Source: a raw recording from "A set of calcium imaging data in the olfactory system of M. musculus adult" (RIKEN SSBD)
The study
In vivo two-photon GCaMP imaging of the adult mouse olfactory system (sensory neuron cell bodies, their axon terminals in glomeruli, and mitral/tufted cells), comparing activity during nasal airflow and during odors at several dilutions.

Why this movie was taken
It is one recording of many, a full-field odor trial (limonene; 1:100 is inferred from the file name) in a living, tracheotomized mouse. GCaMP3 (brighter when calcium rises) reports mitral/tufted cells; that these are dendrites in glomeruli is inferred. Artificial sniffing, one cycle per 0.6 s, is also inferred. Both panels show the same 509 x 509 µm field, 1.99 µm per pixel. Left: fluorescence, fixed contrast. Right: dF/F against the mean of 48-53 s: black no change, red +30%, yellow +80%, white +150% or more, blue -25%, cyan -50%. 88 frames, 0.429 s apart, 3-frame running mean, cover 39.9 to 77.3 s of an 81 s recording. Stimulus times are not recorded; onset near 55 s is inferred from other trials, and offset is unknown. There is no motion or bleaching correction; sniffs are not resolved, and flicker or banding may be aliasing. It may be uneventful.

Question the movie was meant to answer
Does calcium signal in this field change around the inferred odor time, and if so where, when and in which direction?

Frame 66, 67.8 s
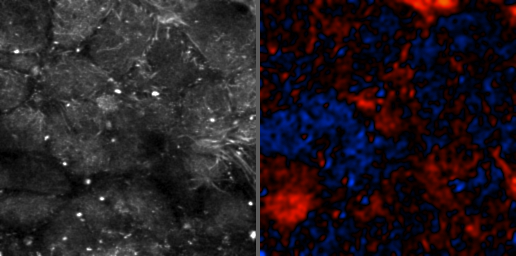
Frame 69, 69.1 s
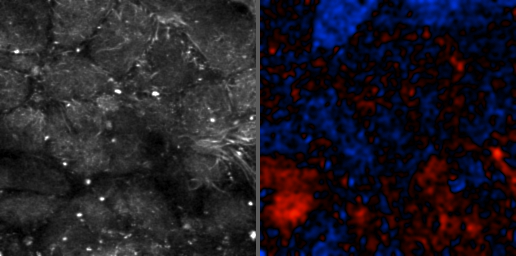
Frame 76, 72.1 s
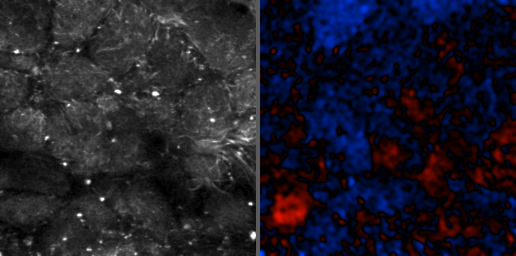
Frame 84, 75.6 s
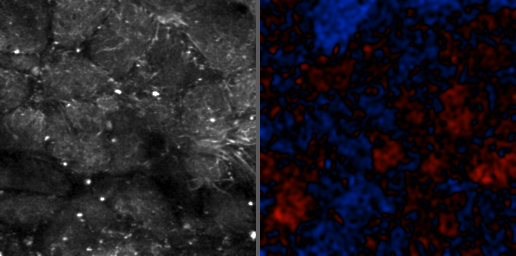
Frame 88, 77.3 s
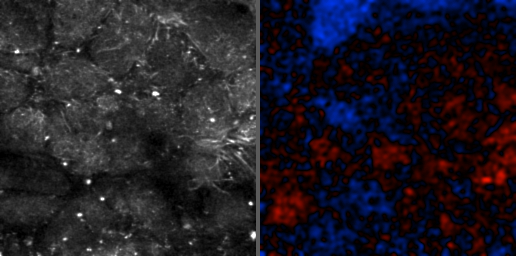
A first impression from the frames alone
One glomerulus keeps its calcium raised for about ten seconds after the others have fallen. Seen: the core of this glomerulus holds about 20-29% above reference through 71.7 s and fades slowly to about 12% by 77.3 s. The adjoining lower glomerulus, recruited in the same frame at onset, returns to or below reference. Neighbouring glomeruli sharing an onset but not an offset argue against lingering odor in the air stream as the whole cause. Notes report the afterglow in all three trials. Inference: slow release of limonene from a high-affinity receptor, slowly declining glutamate release, or persistent tuft depolarization could give this channel a trace of the past odor.

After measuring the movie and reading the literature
One smell-map unit stays active after others stop
In three of three limonene trials in what looks like one imaged field, one glomerulus (a relay unit in the mouse smell center) keeps a slowly fading calcium signal until the movie ends, about nine seconds after most neighboring units have dropped to or near their starting level, but the movies cannot tell whether leftover odor or the nerve circuit causes it.

The cause cannot be tested here: there is no odor trace, blank-air trial, dose series or imaging of the sensory terminals. What follows is one field, presumably one mouse, in three limonene trials.

When limonene reaches the nose, many glomeruli brighten together and then adapt. Around 67-68 s most switch off; odor offset is inferred from this fall, since the record has no stimulus times. I divided the responding area into 21 territories. Most return to or below reference. Three stay above their own pre-odor range at 69-71.7 s in all three trials, one of them partly sharing the core's pixels. Only one, the core just below the left dark gap, is above that range both then and when the movie ends.

In the core, calcium passes from about 0.31-0.39 late in the odor to 0.21-0.24 just after the fall and 0.12-0.15 at 75.6-77.3 s. It decays with a constant near 20 s during odor and 13 s afterwards, so it fades through the offset rather than holding. Its outline overlaps 83-88% between trials. Drift, motion, chance patches and the 3-frame averaging are far too small to produce it. The excerpt ends 9-10 s after the fall, so the return to baseline is not seen.

The tail is not wholly unique. A small patch at x 185, y 197 keeps an equal fraction of its late signal at first, though it is weaker and nearly gone by the end. Absolute size is uncertain about twofold between the two panels.

A strip touching the core responds nearly twice as strongly yet reaches zero in about 1.5 s. The tail is therefore not a property of the sensor or the whole field. This does not reveal the mechanism. Unequal offsets exclude only a residue that all receptors report equally; one sensitive receptor could still detect a weak residue. I favour prolonged input at about 45%, with tuft or circuit persistence at about 35%. I lowered the first after a test went against it: slow adaptation during odor does not predict the tail, and the slowest-adapting territory has none.

Prolonged glomerulus-specific returns to baseline after odor are already reported for glutamate onto mitral/tufted dendrites (PMC8059884). What remains new is only this limonene case in calcium. The source paper was not retrievable, and its Fig. S4 may plot these traces.

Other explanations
Circuit or tuft persistence (about 35%). Prolonged tuft depolarization or recurrent excitation after input stops.
- For: signal is labelled mitral/tufted; many neighbours go below reference after odor, so post-odor circuit effects are plausible; slow adaptation fails to predict the tail, which weakens the input-side argument.
- Against: no direct evidence; untested.

Glomerulus-specific calcium clearance or mixed cell types in the ROI (about 15%).
- For: dendritic M/T identity is inferred; PMC4219419 reports slower, more variable calcium decay in glomerular-layer interneurons than tufted cells.
- Against: the adjacent brighter strip clears in 1-2 s.

Out-of-focus light or an off-response in neighbouring tissue (about 4%).
- For: the dark area above the core shows a post-odor rise.
- Against: that rise is smaller and briefer; the core's column profile is 0.17-0.24 inside and about zero on both sides.

Motion, bleaching, baseline choice, averaging or display (about 1%).
- Against: sub-half-pixel shifts, drift at most 0.015, both panels agree in sign and shape, 3 of 3 trials. A 3-frame mean smears an instant offset over only two intermediate frames.

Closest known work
PMC8059884 (opened), nearest. Glutamate imaging onto M/T dendrites in mice.
- Same: 'prolonged increases that returned slowly to baseline after odorant offset', differing between glomeruli for the same odorant, and repeating across presentations.
- Differs: glutamate not calcium, 2-4 s odor, other odorants.
- Left as new: only a limonene instance in calcium after an apparent odor period of about 12 s, with a bordering territory that switches off.

PMC3761593, Patterson et al. 2013, odor afterimage. Not openable; known only from its citation in PMC8059884.

Matsumoto et al. 2009, odor-induced persistent mitral discharge. Seen only in that reference list; not found by search.

PMC3578271 (passages read). Transient offset responses in juxtaglomerular neurons; resembles the dark-area rise, not the slow tail.

PMC4219419 (passages read). Cell-type differences in calcium decay and long-odor dynamics; r-limonene did not activate its dorsal window.

PMC6768483 (passages read). Some lateral glomeruli respond after odor; not a carried-over decay.

PMC13684750 (passages read). Slower mucosal dynamics through metabolism, on sub-second scales and with esters.

PMC6397952 and PMC12236928 were also searched for offset, persistence or afterimage and gave nothing relevant.

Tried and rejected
- Tissue motion: local shift at most 0.45 px.
- Baseline drift: at most 0.015 against 0.20-0.22.
- Chance patch: core-sized boxes elsewhere at most 0.078.
- Display saturation: tail is inside the linear red range; grey panel shows the same shape.
- 3-frame averaging: smears a step by two intermediate frames only.
- Slow sensor in general: most regions fall in 1-2 s.
- Slow adaptation as a predictor of the tail, which my first version used as support: rejected, rho 0.37, p 0.10, with a clear counterexample.
- Rebound within the core: small bumps around frames 66-72 are not consistent between trials.
- Onset order as an affinity test: top regions start up to about one frame later than bottom ones, in line with raster scan (inference); too coarse.
- Late rises at the right margin (x 239, y 173 and x 213, y 170; 0.04-0.08 at the end): not pursued.

